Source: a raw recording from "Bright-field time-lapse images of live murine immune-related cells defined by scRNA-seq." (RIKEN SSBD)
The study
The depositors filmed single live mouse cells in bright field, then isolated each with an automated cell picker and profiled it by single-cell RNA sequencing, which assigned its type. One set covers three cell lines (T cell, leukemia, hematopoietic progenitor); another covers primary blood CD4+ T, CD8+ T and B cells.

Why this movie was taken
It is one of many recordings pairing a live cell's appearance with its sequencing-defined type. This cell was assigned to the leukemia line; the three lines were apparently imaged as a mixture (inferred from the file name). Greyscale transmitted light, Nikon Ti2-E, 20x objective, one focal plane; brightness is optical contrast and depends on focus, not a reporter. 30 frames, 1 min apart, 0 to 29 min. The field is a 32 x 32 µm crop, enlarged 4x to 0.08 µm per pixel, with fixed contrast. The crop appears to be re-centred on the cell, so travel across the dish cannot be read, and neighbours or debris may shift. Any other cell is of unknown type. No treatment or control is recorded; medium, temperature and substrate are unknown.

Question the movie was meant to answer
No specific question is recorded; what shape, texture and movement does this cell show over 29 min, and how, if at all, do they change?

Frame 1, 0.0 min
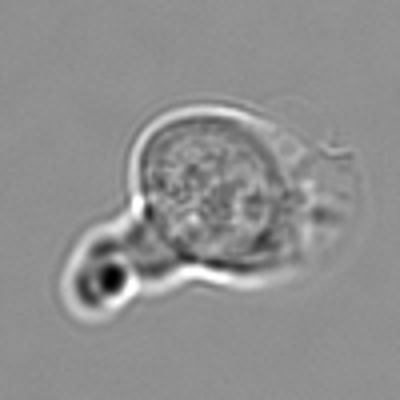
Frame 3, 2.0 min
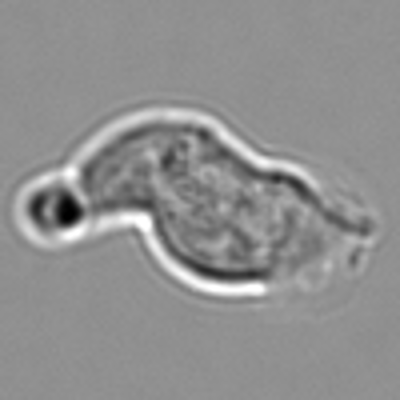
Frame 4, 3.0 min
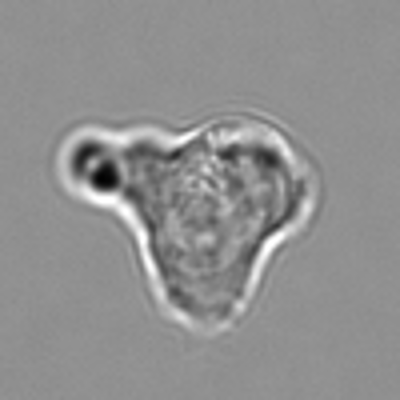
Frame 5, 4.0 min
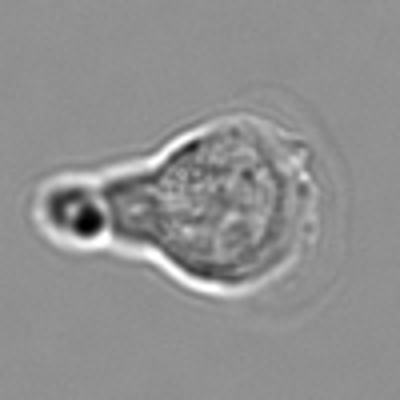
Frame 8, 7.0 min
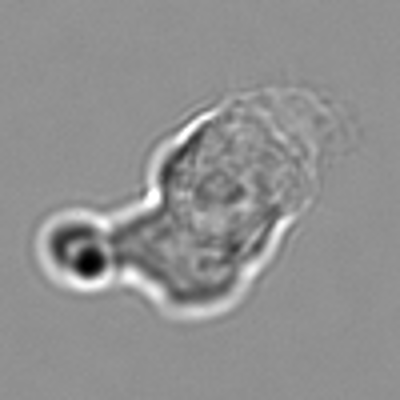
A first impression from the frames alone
The bulb's contents keep nearly the same direction in the dish while the body swings around them. Seen: the dense spot lies on the neck side of the bulb at 0-2 min, but beside one flank by 14-16 min and afterwards. By rough eye estimate, the line from crescent to spot stays within about 60-65° in the image, while the tail-to-body axis sweeps about 130-140°. From 3 to 9 min the axis turns about 50° with little change in the spot's direction. From 13 to 15 min the two turn opposite ways. Inference: the bulb may be a pivot held on the dish, with the body rotating about it through a flexible or twisting neck, rather than a rear cap that turns with the cell. This could explain both the spot's apparent drift to one flank and the large swings. The main alternative is optical: slightly oblique light or lens asymmetry could shade any dense sphere in a fixed direction. However, the angle does change from 0 to 3 min, and the spot is nearly concentric with its bright ring at 10 min, so the direction is not completely fixed.

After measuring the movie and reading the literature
Cell's tail knob is dragged, seldom a pivot
In one crawling leukemia cell, the dark spot in the tail knob is not held in a fixed direction: it turned with the neck in the first three minutes and later switched sides once, and the knob was dragged along in eight of the nine large body swings, staying nearly still in only one.

This leukemia cell crawls with a ruffling front and drags a small bulb on a neck, probably a uropod (inference). A dense spot and a crescent lie in the bulb. The first reader proposed that they keep one direction in the dish because the bulb is a pivot. All counts below are from one cell.

The spot does vary less than the axis (circular SD 19-24° against 37-41°), and over the whole movie it is not positively correlated with the neck (r = -0.26). But it spans 87-89°, and in the first three minutes it turned 69° with the neck's 66°, against a ±29° error for a fixed spot. After that, step-by-step co-rotation is marginal: 0.54 against a null reaching 0.52 for the spot, and inside the null for the crescent. So neither "fixed in the dish" nor "always turns with the neck" holds.

The spot changed flank once in 29 steps, during a fast turn at 11-14 min. The bulb was briefly in another focus at 12 min. Roll of the bulb, movement of the inclusion and re-forming of the neck cannot be told apart with one focal plane and 1-min sampling.

The crop is re-centred, so travel was recovered from the faint fixed background pattern; a static cell gave 0-1 px. The bulb travelled 45 µm net in 9 min and 12-17 µm per minute around the flip. The four fastest links are weaker than the rest: some matches were tied or conflicting, though one agrees with a neighbouring cell. Of nine axis swings of at least 15°, the bulb moved more than 2 µm in eight and under 1 µm in one, at 16-17 min, when the axis swung 38° and the body centroid moved 8.4 µm. In that step the spot hardly turned, as a pivot predicts, but it is a single step. From 17 to 21 min bulb and body were both quiet (axis range 11°). Adhesion was not tested.

Could processing cause this? Re-centring hides travel but does not rotate the image, and no frames were averaged. Four-fold enlargement and halo-based centring limit angle precision, included as jitter. Projection in one plane could mimic the flank change. Fixed shading is unlikely as sole cause, but no unrelated dense sphere was available. None of five other movies has such a bulb.

The record does not report it and no source paper was found. The nearest opened work says lymphocyte rears may be detached or adhesive depending on ligand. What remains new is one flip and one swing, in one cell.

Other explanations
1. Bulb pinned throughout, contents fixed in the dish frame. For: small spot spread; the frame 17-18 swing, 1 of 9. Against: bulb moved 2.1-15.9 µm in the other 8, and spot turned 69° in frames 1-4. 3%.

2. Fixed-direction optical shading. For: spot mostly to the lower right; static cell other3 has a slight upper-left halo excess (150°, about 3 grey levels); spot and neck uncorrelated over the movie. Against: halo asymmetry is small or inconsistent in direction in five movies; the 69° turn. No unrelated dense sphere was available, so the decisive test could not be run. 10% as sole cause; a partial contribution remains possible.

3. Axial roll of the bulb about its neck. For: transverse offset -11, -3, +11 px in frames 12-14 and a focus change in frame 13. Against: in-plane turning gives the same projection; along-neck offset was not constant (8-24 px). 20%.

4. Inclusion moved inside the bulb, or the neck re-formed at another point of it. For: along-neck offset falls from 24 to 2-9 px from frame 16 on. Against: not separable from 3. About 35%.

5. The still bulb is just a general pause. For: the body also settles after frame 18, and in frames 18-22 the axis ranges only 11°. Against: the 8.4 µm body step in frames 17-18 and 6.1 µm in frames 15-16 with bulb steps of 0.9 and 2.3 µm. It explains most of the window apart from those one or two steps.

6. Body centroid shifts reflect front extension rather than rotation. Not separated; likely contributes.

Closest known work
Nearest opened: PMC8058417 (passages), human effector T cells. Same: lymphocyte rears can be held or free; it reports rear-biased VLA-4 adhesiveness and uropods often detached on ICAM-1. Differs: bead and flow assays, no swing about the rear or inclusion orientation in the passages read. Left as new: only the single flank change of an inclusion and one swing about a near-still bulb, in one cell.

PMC2808253 (opened, a check, passages): CCRF-CEM cells on ICAM-1. Same: uropod loss linked to turning; elongated tails that eventually detach. Differs: drug-treated, no tracking of uropod contents in passages read.

PMC9630475 (opened, a check, passages): infected neutrophils with a uropod retraction defect. Same: held rear. Differs: elongation rather than swinging in passages read.

PMC3808352 (abstract only): neutrophil uropod retraction without filamin-A.

PMC7010256 (abstract only): CLL cells polarise with a uropod.

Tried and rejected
- Spot fixed in the image for the whole movie: rejected by frames 1-4.
- Spot rigidly fixed in the cell: rejected by the flank change.
- Whole-movie pivot: rejected by dish-frame tracking.
- General co-rotation with the neck: my first stronger wording was withdrawn; outside frames 1-4 it is marginal.
- 15-21 min as a sustained pivot: narrowed to one large step.
- Oblique shading: halo harmonics small or inconsistent, but no independent dense sphere to test.
- Background registration: the first filter was ambiguous at frames 11-14. Later evidence there is uneven: strong for frames 13 and 14 (z 22.8, 31.2), modest for 11 (12.7 against 9.7), 11-12 (11.1 against 7.0) and 11-13 (12.0 against 7.8). The direct 12-13 match was a tie between two shifts (both 7.6), 10-12 did not match the adopted path (7.4), and the direct join of the early and late mosaics gave a conflicting weak peak (10.8 against 9.6), where the adopted path leaves almost no overlap.

